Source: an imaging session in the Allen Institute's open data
# Switched by a glance, quieted by a stop to drink: upper-layer neurons in the visual cortex of a working mouse

One neuron in this mouse's primary visual cortex looks hopelessly unreliable. Shown its favourite photograph, it fires on 38% of flashes and ignores the rest. Most of that unreliability disappears once the eye is watched. With the eye toward one side of its usual range the cell fires on 92% of flashes, and toward the other side on 4%. It is an extreme case, but not the only one.

The circuit around it holds other surprises. Half of its activity falls in the blank gaps between pictures, carried mostly by a separate set of cells. It nearly shuts down for about a second when the mouse stops to drink, then rebounds. And the burst that marks a new picture is partly imitated by the mouse's own eye movements, which do not fool the animal.

## The circuit and the experiment

Excitatory neurons in layer 2/3 of primary visual cortex (V1) combine input about small patches of the retinal image and pass the result to higher visual areas. Local inhibition keeps their firing sparse. Here 110 of them, 175 µm deep in a 116-day-old male mouse, were imaged 31 times a second with the calcium indicator GCaMP6f. An "event" below is a detected calcium rise. It probably reflects a short burst, and many single spikes will have gone unseen.

For an hour, one of eight familiar photographs flashed for 0.25 s, followed by 0.5 s of grey. The picture repeated until it changed. Licking after a change earned water, and licking early postponed the change. About 4% of flashes were omitted. Grey screen came before and after the task, and a short film ended the session.

The mouse had met these pictures in 14 earlier sessions but performed poorly. It reported 86 of 199 changes (43%) and ended 483 of 711 trials by licking early. It licked on 10 of 29 sham changes (34%), in which the picture stayed the same, and on 20% of all 620 repeats shown when a change could have come. It ran 78% of the time. All measurements come from this one session; other work and guesses are marked as such.

## 1. A few cells do most of the work, and a film recruits different ones

Of the 110 cells, 84 distinguished the pictures better than chance, but most fired rarely. The median cell produced one event a minute. Only 25 cells, called dependable below, answered more than a tenth of the flashes of their best picture. The 11 most active cells supplied 65% of all activity, measured as summed event size. Even so, the population's fluorescence identified the picture on 89% of held-out flashes, against 12.5% by chance.

The quiet cells were not simply weak. During the film, the task's 11 leaders supplied just 16% of activity, although they had still supplied 64% in the task's last ten minutes. A cell's activity in the task barely predicted its activity in the film (rank correlation 0.11, against 0.83 between the two halves of the task). Eleven of the 26 cells with no picture preference answered the film repeatably. One gap-firing cell of the kind described next went from 1 event a minute to 51.

The likely cause is narrow tuning with a high firing threshold: eight still pictures happen to contain the right feature for only a few cells. The film also moved and was watched without a task, and either difference could contribute.

## 2. A second population fires between the pictures

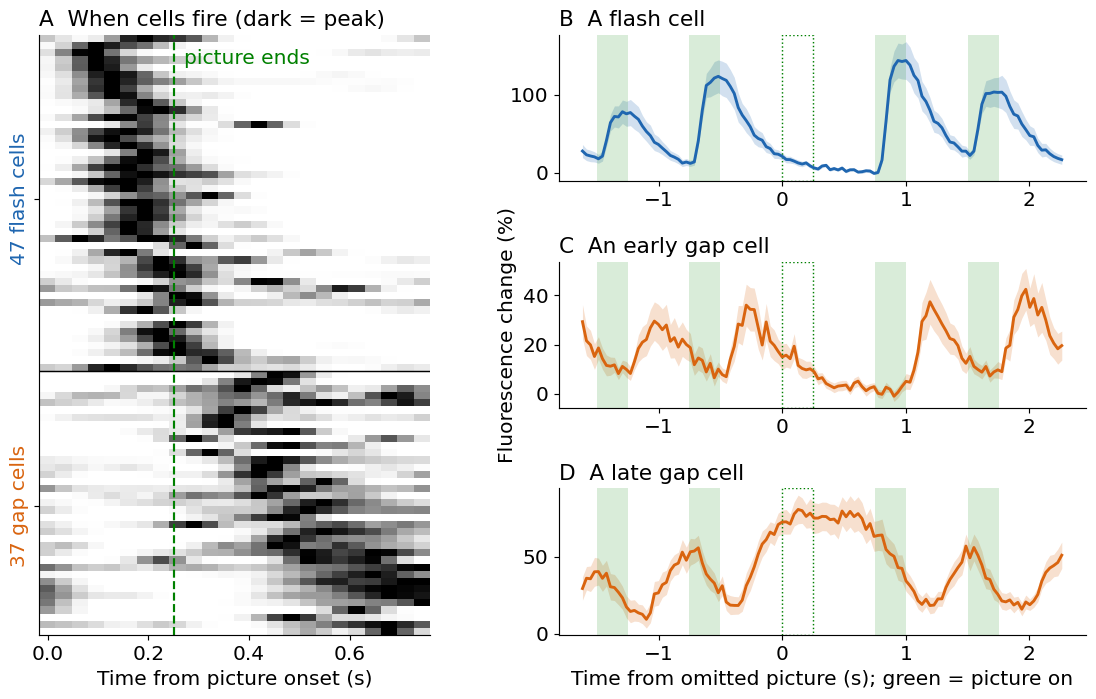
*A: timing of each selective cell's response to its best picture, ordered on half the trials and shown for the other half. B–D: three cells around an omission of their best picture. Bands are standard errors.*

The selective cells fell into two groups. Forty-seven "flash cells" fired during or just after the picture, beginning about 65 ms after it appeared and typically peaking at 0.19 s. Thirty-seven "gap cells" fired mainly after it had gone, typically peaking about 0.5 s after onset, with peaks spread across the whole grey interval. The 60% of each cycle left after the flash response had died away held 52% of the population's activity, and just three cells supplied half of that. The division was sharp in strong cells and less certain in weak ones: 66 of the 84 fell in the same group in both halves of the data.

As a group, gap cells were less choosy. On held-out trials their best picture accounted for about 30% of their activity, against about 65% in flash cells. They were also more active on a steady grey screen, with a median of 1.9 events a minute against 0.7. Yet they kept some record of what had just been shown. Fresh events in the last quarter second of the gap identified the preceding picture 32% of the time.

Omissions exposed two behaviours. Early gap cells needed a picture to end and lost their response when none came (panel C). Late gap cells built up until the next picture cut them off (panel D). The clearest one produced about 120 events a minute late in the gap and none once its picture returned. If the picture was omitted, it carried on at 130. Five of the nine dependable gap cells were cut off in this way. Fluorescence rose during omissions in 11 cells but substantially in only five, and all five were gap cells.

Earlier work on this task found such ramping common in VIP inhibitory neurons and rare in excitatory cells (Garrett et al., eLife 2020). Here it appears in a small but vigorous excitatory minority. It need not signal a violated prediction. A cell that is inhibited by pictures and rebounds afterwards would do the same, and the gap cells' activity on plain grey favours that simpler guess.

## 3. Small eye movements switch some cells on and off

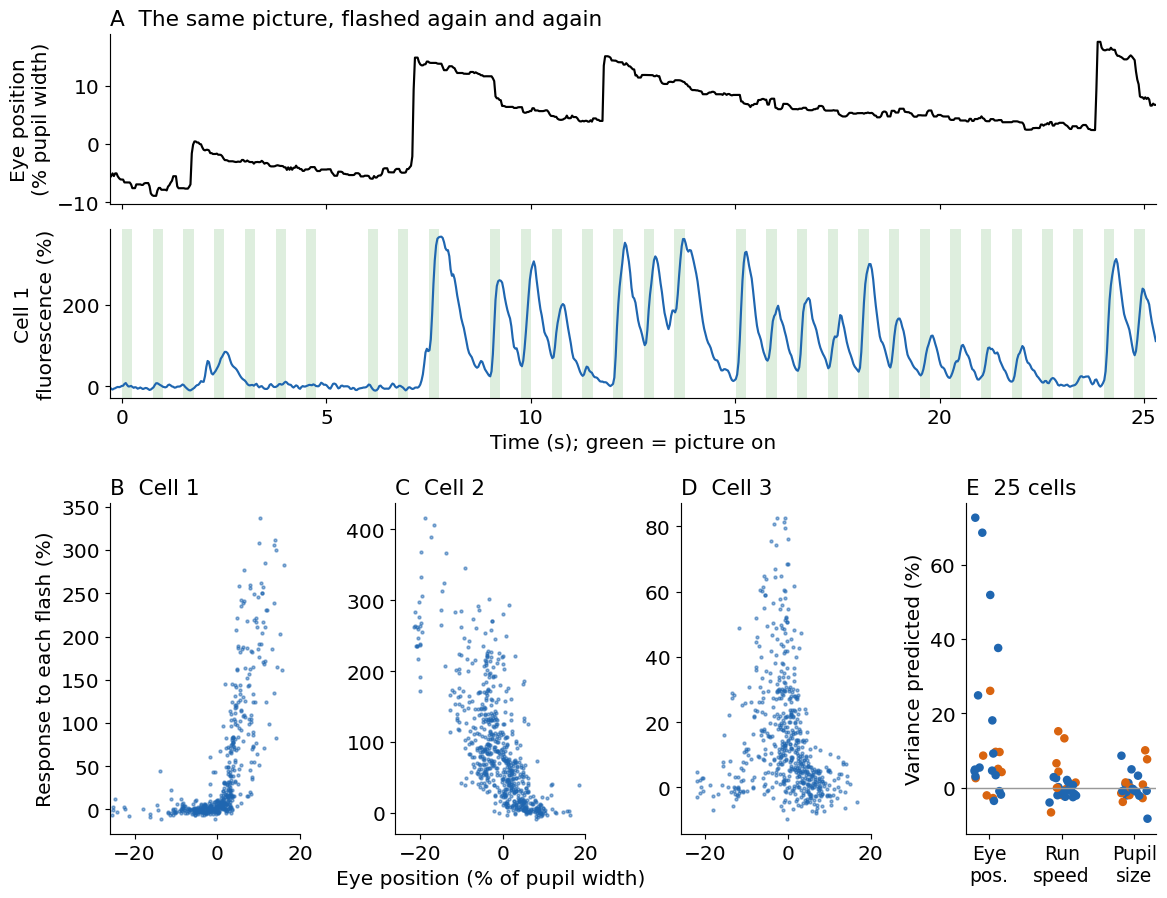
*A: a selected stretch of horizontal eye position and one cell's activity. B–D: three selected cells, one dot per repeat of the best picture. E: held-out variance predicted in the dependable cells (blue, flash cells; orange, gap cells).*

The eye traced a sawtooth. It made about eight saccades, or rapid jumps, a minute, each typically moving the pupil by 12% of its own width. Between jumps it drifted, in the same direction in 97% of long pauses.

These movements mattered more than running or pupil size, at least in a mouse that seldom stood still. In 16 of the 25 dependable cells, eye position predicted the response beyond what running, pupil size, licking, brain motion and elapsed time could explain. The effect was uneven. Eye position predicted 14% of flash-to-flash variance on average and only 5% in the median cell, but 52%, 69% and 73% in three strong cells. Running speed and short-term pupil changes each averaged under 1%.

The sensitive cells favoured different positions. Between the outer fifths of the eye's range, the cell in panel B went from firing on 4% of flashes to 92%. Most of that switch took place over about 6% of a pupil width, half a typical saccade. The cell in panel C went the other way, from 97% to 22%. The one in panel D preferred the middle.

Slow drift of the recording cannot account for this, because responses jumped when the eye jumped. In the three most sensitive cells, the change in response across a gaze shift correlated with the shift at 0.72 to 0.78 in magnitude. Nor did eye position drive these cells by itself: at their favoured positions they stayed nearly silent for the other seven pictures.

The probable mechanism is plain geometry. A receptive field is fixed to the retina, so moving the eye slides an edge or patch into or out of it. Receptive fields were not mapped here, so this is an inference. The population coped better than its most sensitive members: picture identification fell only from 91% near the central eye position to 80% at the extremes.

## 4. Cells share little variability, and the eye creates some of it

Across repeats of a picture, the average pair of cells fluctuated almost independently (correlation 0.007). Flash cells with the same favourite picture were somewhat more alike than those with different favourites (0.04 against 0.01). These figures are probably underestimates, because most cells were nearly silent and the shared background glow was thoroughly subtracted. With more of that glow left in, the average is about 0.1.

Dependable cells viewing a shared favourite were more varied. Their 41 pairs ranged from −0.37 to +0.65. The two most negative pairs, which had one cell in common, looked like mutual inhibition but merely preferred opposite eye positions. With the eye accounted for, their correlations of −0.37 and −0.29 became 0.03 and 0.01.

The strongest positive links survived. The best pair, about half the imaged field apart, still correlated at 0.45 after allowing for eye position, running, pupil, licking and time. Common input or direct connections could bind such small groups; the recording cannot say which.

## 5. The circuit goes quiet when the mouse stops to lick, then overshoots

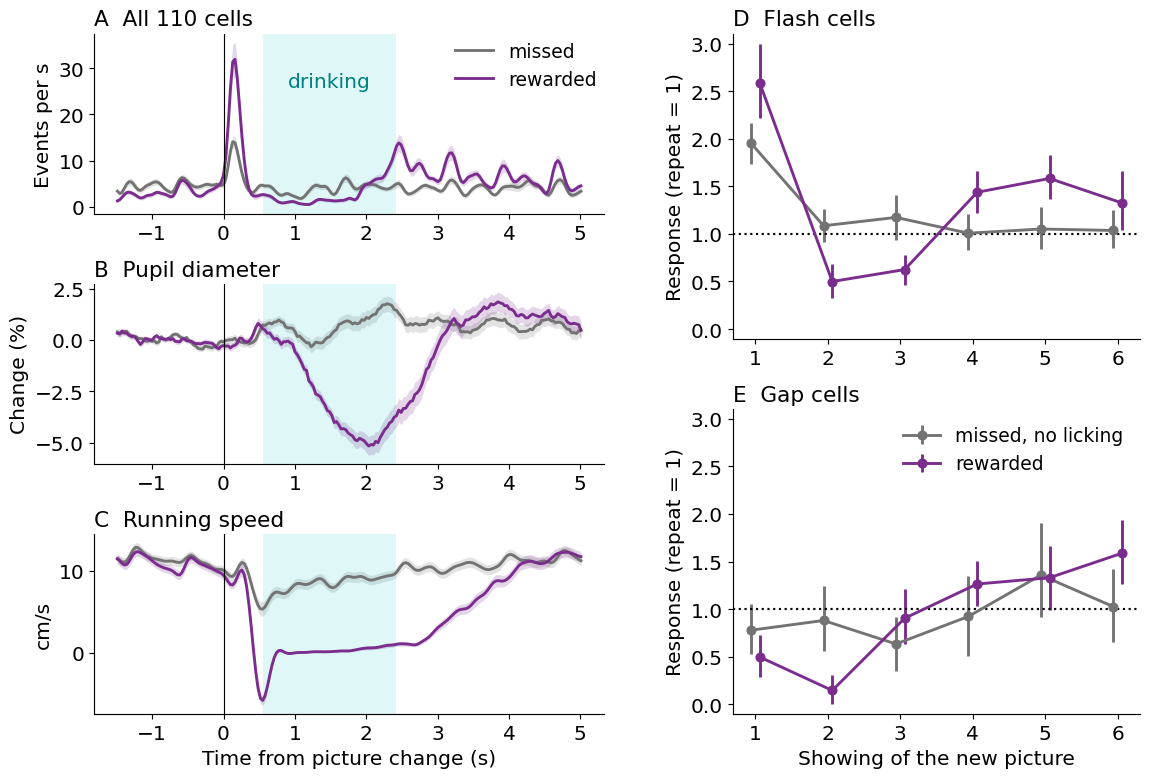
*A–C: averages around 86 rewarded and 113 missed changes; shading marks the typical drinking period. D–E: responses to successive showings, with 95% intervals. Here and below, 1 is the average response to a sixth or later showing.*

On reporting a change the mouse braked hard and drank for about 1.9 s while the pictures kept flashing. From 0.25 to 1 s after reward, the whole population produced 1.0 event per second. That compares with 4.7 over the task, 3.1 at the same moment after missed changes, and an already low rate of about 3 just before rewarded ones. Activity fell below average in 24 of the 25 dependable cells. The lull lasted a little over a second and lifted before the last lick.

On the second showing of the new picture, flash cells gave 0.50 of their usual response and gap cells 0.14. After misses without licking they gave 1.09 and 0.88, so repetition alone does not explain the dip. Picture identification dropped to 61%, against 86% after misses. The pupil narrowed by 5%, reaching its minimum 1.4 s after reward.

As drinking ended, the circuit overshot to 9.6 events per second, and flash cells gave about 1.5 times their usual response. Longer drinks had later rebounds in the neuropil, the surrounding mesh of axons and dendrites (rank correlation about 0.5). The overshoot appeared even when the mouse was still standing, and on trials without a saccade.

Licking did shift the brain slightly. But the median cell dimmed by only 1.4%, too little to suggest that cells had left the focal plane. Allowing for eye position changed almost nothing.

Neither the dip nor the overshoot needed water. In 82 unrewarded bouts of four or more licks, during which the mouse usually braked too, the population fell to 1.7 events per second for the first half second, against 1.6 with reward. After the last lick it overshot to 9.0. These bouts typically lasted only 0.6 s, and their lull was correspondingly brief. Only rewards brought a lasting silence, but they also brought much longer licking.

Braking may matter more than the tongue. Flash cells were not suppressed when the mouse licked while still running (0.96), and hardly at all during sustained stillness. On about 30 flashes when it braked without licking, they gave roughly half the response seen in steady running at the same stage of the task. Those stops left the total event rate near normal, however, so braking alone may not be enough.

Electrode recordings in the same task found that 86% of reward-modulated V1 neurons were suppressed (Frontiers in Behavioral Neuroscience 2026, PMC13752079). Pupil size is known to track noradrenaline and acetylcholine inputs to cortex (Reimer et al., Nature Communications 2016). One guess is that stopping to lick briefly withdraws this arousing drive, and that its return finds rested synapses.

## 6. Saccades partly imitate the change signal without fooling the mouse

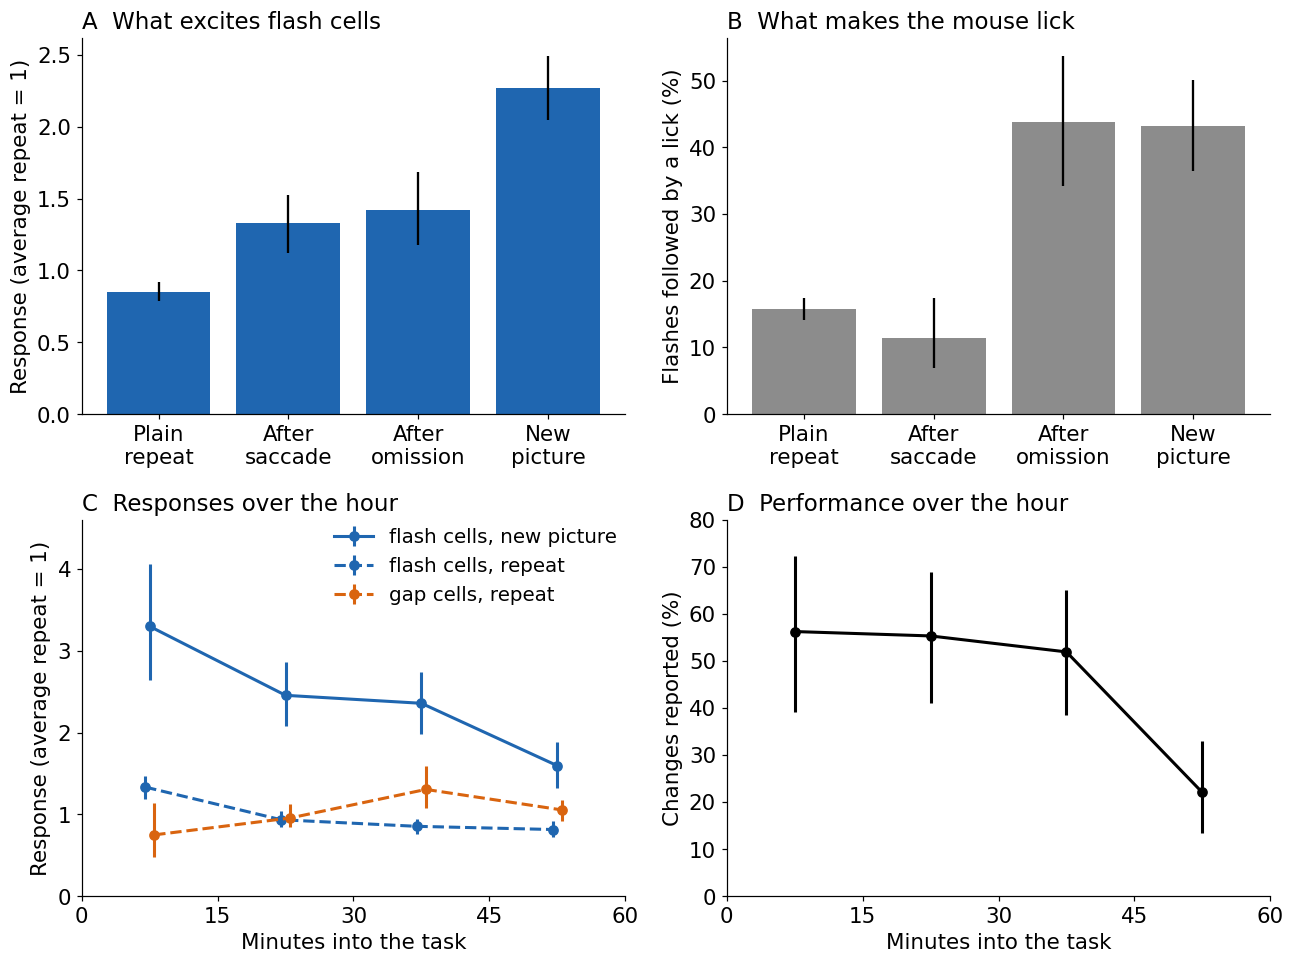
*A–B: flash-cell responses and licking for four kinds of flash; repeats are limited to those at least 2 s after a lick. C–D: the task in quarters. Error bars are 95% intervals.*

A new picture drove flash cells 2.3 times as strongly as a repeat, and 38 of the 47 showed an increase. Adaptation was almost complete in one step. On misses without licking, the response fell from 1.95 to 1.09 by the second showing. Beyond twenty showings it was still 0.98. Gap cells had no such burst, giving 0.78 after missed changes.

One omitted flash partly restored the flash cells, raising the next response from 0.85 to 1.42. The mouse acted as though the picture had changed. It licked after 44% of those flashes, against 16% of plain repeats and 43% of true changes. Both effects fit a published model in which depressing synapses hold the memory of the last picture, so that a strong response signals a change (Hu et al., PLoS Computational Biology 2021).

Saccades complicate that account. The first flash after a saccade evoked a response of 1.33, about as large as after an omission, though well short of a true change. Yet the mouse licked on only 16 of 141 such flashes (11%), against 42 of 96 after omissions. The contrast held in the first 45 minutes, when it was most engaged (14% against 53%). The size of this population's response therefore cannot by itself determine the lick.

A saccade may move the picture onto unadapted inputs, but it excited these cells even with no picture present. Across 51 saccades on the steady grey screen, the flash cells' combined rate tripled for half a second, from 2.0 to 6.3 events per second. The screen's edges sweeping over the retina could do this. So could the non-visual saccade signal that V1 is known to receive from the pulvinar nucleus of the thalamus (Miura and Scanziani, Nature 2022), and such a signal might let the brain discount self-made changes. Alternatively, the mouse may make saccades when it is not ready to lick, or may use the long blank of an omission as a cue.

## 7. Flash responses fade over the hour while gap responses hold

The flash cells' response to a new picture halved, from 3.3 in the first quarter hour to 1.6 in the last. Their response to repeats fell from 1.33 to 0.81, mostly early on. The neuropil's response to changes also fell, from about 5% to 2%. Gap cells did not fade, going from 0.75 to 1.05 with wide uncertainty.

Bleaching is an unlikely cause, since the median cell grew 8% brighter. The imaged field did drift, so a slow change of focus cannot be excluded, but a cell's loss was unrelated to its change in brightness. The decline also survived allowing for eye position and running. Drowsiness fits poorly, because the pupil widened by 21%. Slow adaptation and waning motivation both remain plausible.

Performance held at 52–56% for three quarters of the hour, then dropped to 22%. It also depended on the picture, one of which was reported on only 2 of 24 changes. Time and picture together inflate the apparent link between cortex and choice. On average 5.1 cells fired to reported changes and 2.5 to missed ones. Comparing only the same picture in the same quarter hour shrank the difference to 1.4 cells (p = 0.03). The corresponding difference in fluorescence was not significant (p = 0.23).

Most misses were not failures to represent the picture. These cells identified the new picture on 84% of missed changes and 90% of reported ones. Their signal that it had changed was less secure: it marked 67% of misses and 81% of reported changes, at a threshold that also marked 16% of repeats. Nearly half of all misses came in the last quarter hour, when the mouse licked much less. In this mouse, one small patch of V1 often held the answer, and many errors probably arose in whether and how the rest of the brain used it.

